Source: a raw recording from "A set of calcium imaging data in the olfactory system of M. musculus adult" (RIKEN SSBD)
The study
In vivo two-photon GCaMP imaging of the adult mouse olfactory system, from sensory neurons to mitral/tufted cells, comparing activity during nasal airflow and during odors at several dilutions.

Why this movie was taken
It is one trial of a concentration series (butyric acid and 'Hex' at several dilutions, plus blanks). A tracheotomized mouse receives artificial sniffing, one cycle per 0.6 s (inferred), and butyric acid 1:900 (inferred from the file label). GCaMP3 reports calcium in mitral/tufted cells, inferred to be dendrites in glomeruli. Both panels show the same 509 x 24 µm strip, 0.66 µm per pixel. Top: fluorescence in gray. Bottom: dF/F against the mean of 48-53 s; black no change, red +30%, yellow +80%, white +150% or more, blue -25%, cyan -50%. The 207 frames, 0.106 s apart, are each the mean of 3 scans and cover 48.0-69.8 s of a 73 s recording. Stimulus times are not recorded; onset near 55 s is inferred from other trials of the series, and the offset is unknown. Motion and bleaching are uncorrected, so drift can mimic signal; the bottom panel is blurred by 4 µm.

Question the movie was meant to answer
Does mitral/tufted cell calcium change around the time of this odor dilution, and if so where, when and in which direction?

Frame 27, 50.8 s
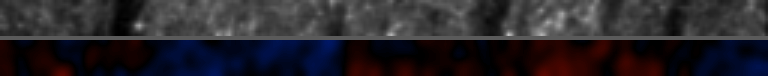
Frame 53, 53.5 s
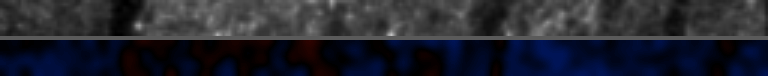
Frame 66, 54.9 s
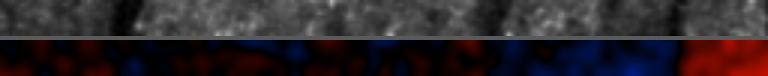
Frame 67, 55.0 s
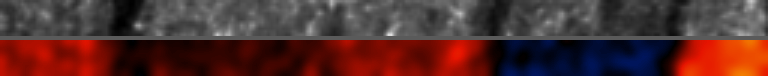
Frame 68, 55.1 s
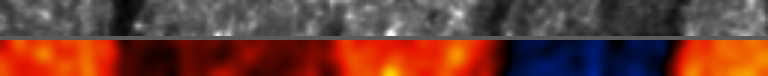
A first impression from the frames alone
Relative sniff phase of glomeruli changes after the odor. Measured in the notes: the silent compartment leads the opposite end by about 0.04 s before the odor and about 0.14 s late, and its lead over the weaker half disappears during the response and then returns. The late lead is visible at 67.9, 68.5 and 69.2 s, when this compartment is raised and the opposite end is still low. Phases stay fixed in the blank. Inference: odor exposure changes latency or local inhibition, giving a timing code even in a glomerulus with no sustained rate change. Slower decay of a larger GCaMP signal, or tissue tilting, could create part of the lag.

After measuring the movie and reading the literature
Sniff-locked timing stays shifted after an odor
In one mouse, small regions of the olfactory bulb that pulse with each artificial sniff changed their relative timing during odor, and in three of four odor trials (one per odor strength) some of them were still shifted by 50 ms or more several seconds after the odor had probably ended.

There was no sniff trace, odor trace or repeat trial, so the cause cannot be tested, and the exact pattern occurs in one of four odor trials.

Between odors every compartment of this strip of mitral/tufted dendrites brightens with each 0.6 s artificial sniff, at its own phase. The first reader claimed that the order changes after butyric acid 1:900. It does. The 'silent' compartment leads the left end by 39-40 ms before odor and 136-152 ms late. Cross-correlation without a sine model gives 35 and 145 ms, and all eight sub-region combinations agree. Its lead over the weaker half, 108 ms, turns slightly negative in odor and is 92-110 ms late.

The processing is unlikely to have made this. Three-scan averaging is unbiased in simulation, sniff-locked motion is at most 0.2 enlarged pixels, and bleed subtraction leaves it. A slower single-exponential indicator decay could add 29-54 ms, not 105, though it may contribute.

After 64 s, at least one pair is shifted by 50 ms or more in three of four odor trials: 1:900, 1:100 and Hex. Butyric acid 1:8100 (largest 31 ms) and the blank (29 ms) show none. But the shifted pairs differ: the silent-to-left lag changes by +106 here, and by -22, +19 and -51 ms elsewhere. The blank's left end itself drifts by 24 ms, so 'fixed in the blank' holds only to about 30 ms.

The lag jumps between 60.9 and 62.1 s, near the probable odor offset (inferred). On the blank's clock the silent compartment becomes about 200 ms early at odor onset and stays so, while the left end partly recovers; without a sniff trace this is inference. Late, the left end is still +19% and the right end -34%. Right-end suppression and late shift go together in the three butyric trials but not clearly in Hex. An incompletely recovered odor response is therefore the best reading; lingering odor, slow excitation and lateral inhibition cannot be separated.

The 'no sustained rate change' part is weak. The compartment's mean is flat (within 5% in odor and late) in one of four odor trials, and here its sniff modulation falls to 0.55-0.73 before recovering. A timing code is untested.

Nearest opened work: odor-evoked phase advance of mitral cells (PMC7378796) and persistent post-odor amplitude patterns (PMC13066794). What may be new is relative sniff phase still shifted seconds after odor. The probable source, Iwata et al. 2017, about phase coding by its title, could not be opened.

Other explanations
1. Odor lingering in line or nose, i.e. a continuing odor response rather than an after-effect: not separable; at least as likely as a circuit after-effect. For: L and R still displaced, dose order within butyric acid. Against simple continuation: L-Sil jumps from about 0 to +123 ms near 61.5 s.
2. Slower decay of larger GCaMP signals in L: about 5% as the main cause. First-order bound 29-54 ms for starting tau 0.3-0.15 s (72 ms at 0.1 s) against 105 ms; a partial share is possible. The bound assumes a one-exponential indicator. L at Bua 1:8100 is more elevated (+37%) with only +19 ms.
3. Motion/tilt: about 2%; z motion was not measured, but uniform phase within compartments and 8 of 8 sub-regions argue against it.
4. Bleed-through/neuropil: about 5%. A change in the mix of mitral and tufted signals within a compartment is not excluded.
5. Sniff-machine glitch: cannot make a relative lag between compartments with fixed delays; could contribute to the absolute advance. Local sniff rate appears slightly lower late in this movie (1.646 vs 1.67 Hz), and pre-odor phases differ between trials.
6. Change in nasal airflow when the valve switches: the blank shows mean-level steps at 55-61.5 s but relative phase stays within about 30 ms; not tested with a solvent-specific flow record.
7. Chance drift or averaging: about 2%. Blank maximum 29 ms; 3-scan averaging is unbiased in simulation. But there is only one blank.

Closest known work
Nearest opened: PMC7378796 (passages read): sniff-locking in GCaMP6f and patch recordings; odor-evoked phase advance in mitral cells. Same: odor moves sniff phase earlier. Different: during odor; no persistence seconds later in the passages read.
PMC13066794 (passages read): M/T dendrite glomerular imaging; odor-specific OFF responses long after odor. Same: long post-odor state. Different: amplitude patterns, no sniff phase in the passages read.
PMC5179112 (passages read): glomerular light input shifts M/T firing earlier in respiration; inhibitory sites shift inconsistently. No persistence.
PMC4672005 (passages read): M/T latency and profile change with concentration and adaptation, during odor.
PMC6597857 (one passage), PMC5719977 (passages): inhalation dynamics, background adaptation; no post-odor phase shift in the passages read.
Iwata et al. 2017 and Patterson et al. 2013 (cited): not opened, no PMC copy found.
Left as new: relative sniff phase still shifted 2.5-8 s after the probable offset.

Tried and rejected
Shared-filter deconvolution left the lag unchanged, but by construction cannot change it, so it is not evidence. Motion with injected control, bleed subtraction, sine-free cross-correlation, sub-regions and 3-scan sampling simulation all failed to remove the effect. R was not used for late phase here because its modulation is x0.04-0.22. My earlier view that the shift grows with concentration was narrowed: it rests on three butyric trials, one each, and the affected pairs differ between them. My earlier statement that shifts in odor were seen in all four odor movies was withdrawn: in Hex the silent compartment is too weakly modulated during odor to be timed. All ten searches were used.

